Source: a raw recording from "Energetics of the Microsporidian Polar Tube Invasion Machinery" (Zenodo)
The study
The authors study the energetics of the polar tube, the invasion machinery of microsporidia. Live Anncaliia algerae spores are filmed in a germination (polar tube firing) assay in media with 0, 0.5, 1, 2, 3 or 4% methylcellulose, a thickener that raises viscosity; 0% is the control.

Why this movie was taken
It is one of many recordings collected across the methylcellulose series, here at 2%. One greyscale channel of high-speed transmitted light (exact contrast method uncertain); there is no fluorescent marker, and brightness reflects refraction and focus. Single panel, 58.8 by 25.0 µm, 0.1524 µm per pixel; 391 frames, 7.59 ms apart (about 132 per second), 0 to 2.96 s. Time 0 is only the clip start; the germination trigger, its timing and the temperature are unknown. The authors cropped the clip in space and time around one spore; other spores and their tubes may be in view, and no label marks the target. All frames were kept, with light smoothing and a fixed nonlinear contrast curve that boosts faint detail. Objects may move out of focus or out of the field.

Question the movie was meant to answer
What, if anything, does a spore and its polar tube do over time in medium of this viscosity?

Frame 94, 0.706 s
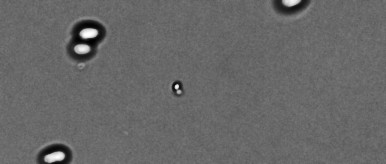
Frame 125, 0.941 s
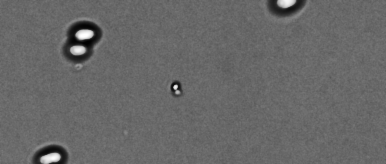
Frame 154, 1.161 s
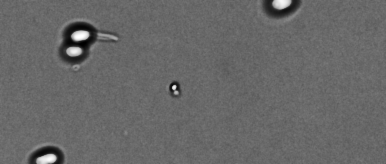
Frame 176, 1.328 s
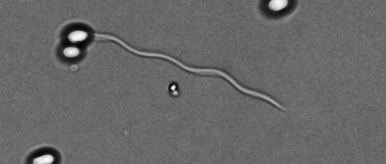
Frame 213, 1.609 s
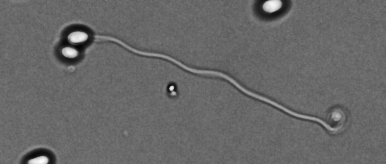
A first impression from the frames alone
Tube length grows almost exponentially: tip speed stays roughly proportional to the length already deployed. Frames: length beyond the rim is about 1 µm or less at 1.093 s, about 3 µm at 1.161 s, about 12 µm at 1.267 s, 32 µm at 1.328 s and 39 µm at 1.351 s. The notes give tip speeds rising from about 20 to 400 µm/s. Inference: growth from 3 to 32 µm in 0.167 s is a rate of about 14 per second, and the intermediate lengths and speeds fall close to that curve until a late roll-off. A simple law with constant pressure and friction proportional to the tube still inside does not fit: matching 45 µm/s at 3 µm and 400 µm/s at 32 µm would need a total near 36 µm, yet the tube passes 39 µm. Growing pressure, easing of a frictional coil or lubrication that improves with speed could provide the positive feedback. The rim hides about a µm of tube, which shifts the fitted rate.

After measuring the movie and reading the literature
Firing tube accelerates, but not truly exponentially
The parasite's harpoon-like tube starts slowly and speeds up about 15-fold before braking, but in this spore it does so unevenly, only two of the six spores measured fit an exponential law cleanly, and the source paper already fits such curves with an S-shape whose early part is exponential.

What counts against the claim comes first. Of six spores traced, two follow an exponential cleanly; three exclude it from below, and the spore in question departs from it with a plateau and a jump. The needed test across the whole 0-4% series, including viscosity dependence, could not be run: only five other movies could be opened.

A microsporidian spore infects by turning a long thin tube inside out at great speed. The first reader proposed that here the tip moves faster in proportion to the tube already out, and that friction on the remaining tube cannot explain it.

The basic rise is seen. Tip tracing in every frame gives about 25 µm/s just after exit, then 48, about 85, 223, 330-360 and 370-390, with braking after about 30 µm; thresholds from 5 to 20 agree. A forced exponential gives 15-16 per second, and a general growth law gives exponent 1.26, so 'roughly proportional' is fair on average. But speed is flat from 5 to 10 µm and then rises 2.6-fold in a few frames; an exponential leaves patterned errors and less smooth forms fit better. The reader's sparse frames straddled this.

Could projection have made it? The tube has even width and contrast along its whole length, so strong tilt is unlikely, and the overall rise would need 86 degrees. Motion blur or one missing frame could sharpen the jump slightly.

Elsewhere, exponents are 0.94 (1%) and 1.02 (0%), agreeing with 1, but 0.62 (3%), 0.31 and -0.03 (two 2% spores). No claim about viscosity is possible from this.

The mechanism is untested. Remaining-length friction alone fails in the main spore. Yet the source's eversion models contain a sheath term that vanishes at half eversion, among others, so the reader's argument does not exclude friction. My floor-drag fit is descriptive: its constant is too small for the tube length seen and it fails in the 1% spore.

The source paper (PMC10942582), by its captions, measured length against time and fitted a sigmoid, exponential at early times. That form fits these six at R2 0.988-0.996, though with errors of 1.2-1.6 µm. PMC7526891 also used a sigmoid and reports high acceleration. Slow start, acceleration and roll-off are thus already published. What remains new is small: exponents differ widely between spores, and one spore shows a plateau and jump. I found no speed-proportional-to-length law in the passages read, and these data do not establish one.

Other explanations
1. True positive feedback, speed proportional to deployed length (about 10%). For: p near 1 in 2 of 6 spores, similar rates (12-16/s with free offset), and p 1.26 in the main spore. Against: plateau and jump in the main spore; 3 of 6 exclude p = 1.
2. Stepwise release in this spore, such as a coil freeing (about 15%). For: 2.6-fold rise near 10-14 µm with the tube in even focus; three segments fit best of the tabulated forms in the main and 3% movies. Against: no such step preferred in the 1%, 0% or 2% spore 8 movies; a few frames only.
3. Helical path or tilt making the plateau and jump (about 7%). For: the tube is wavy. Against: width and contrast are uniform along it. For the whole acceleration, under 2%: it would need about 86 degrees of tilt.
4. Threshold, drift, motion blur or frame timing (under 5%). Against: same speeds with thresholds 5-20; rise lasts tens of frames. A single missing frame cannot be excluded, since drift is too slow to show it.
5. Constant drive with friction on the remaining tube only (about 1%): rejected for the main spore as above; not excluded in 2% spore 8 (rms 0.70-0.88), which is near-constant.

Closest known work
PMC10942582 (source, opened, read in part) is nearest: same recordings, sigmoid fits with an exponential early limb, eversion-dependent friction; differs in giving no speed-against-length law in the passages read. PMC7526891 (opened, read in part): A. algerae maximum about 235 µm/s, maximum acceleration about 1,503 µm/s2, four-parameter sigmoid with R2 0.89. PMC10931468 (opened, read in part): V. necatrix length-time curves, about 281 µm/s, 15 frames/s. PMC10381864 (opened, searched for speed terms): no speed law found. PMC7614130 (everting robot model): abstract only. Left as new: only the spread of growth exponents among spores (about 0 to 1.26) and one spore's plateau and jump.

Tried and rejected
Fitted: constant, quadratic, power, 2- and 3-segment, logistic, remaining-length friction (free total or 100 µm), drag with a floor, and v = k(L+c)^p. Which form wins differs by spore: exponential in the 1% and 0% spores, constant speed in 2% spore 8, three segments in the 3% spore, floor drag in the main spore; exponential, floor drag and logistic nearly tie in 2% spore 3. Drift correction was wrong in 2% spore 8 (contrast inverts with focus), so the uncorrected path was used; a crossing tube near 21 µm makes a false jump there. In the 3% movie a second spore hides 32-36 µm, so only 16 frames were fitted. Not run: the reader's test over all spores and 4% (five-movie limit used); a test of viscosity dependence, with one spore per other condition.

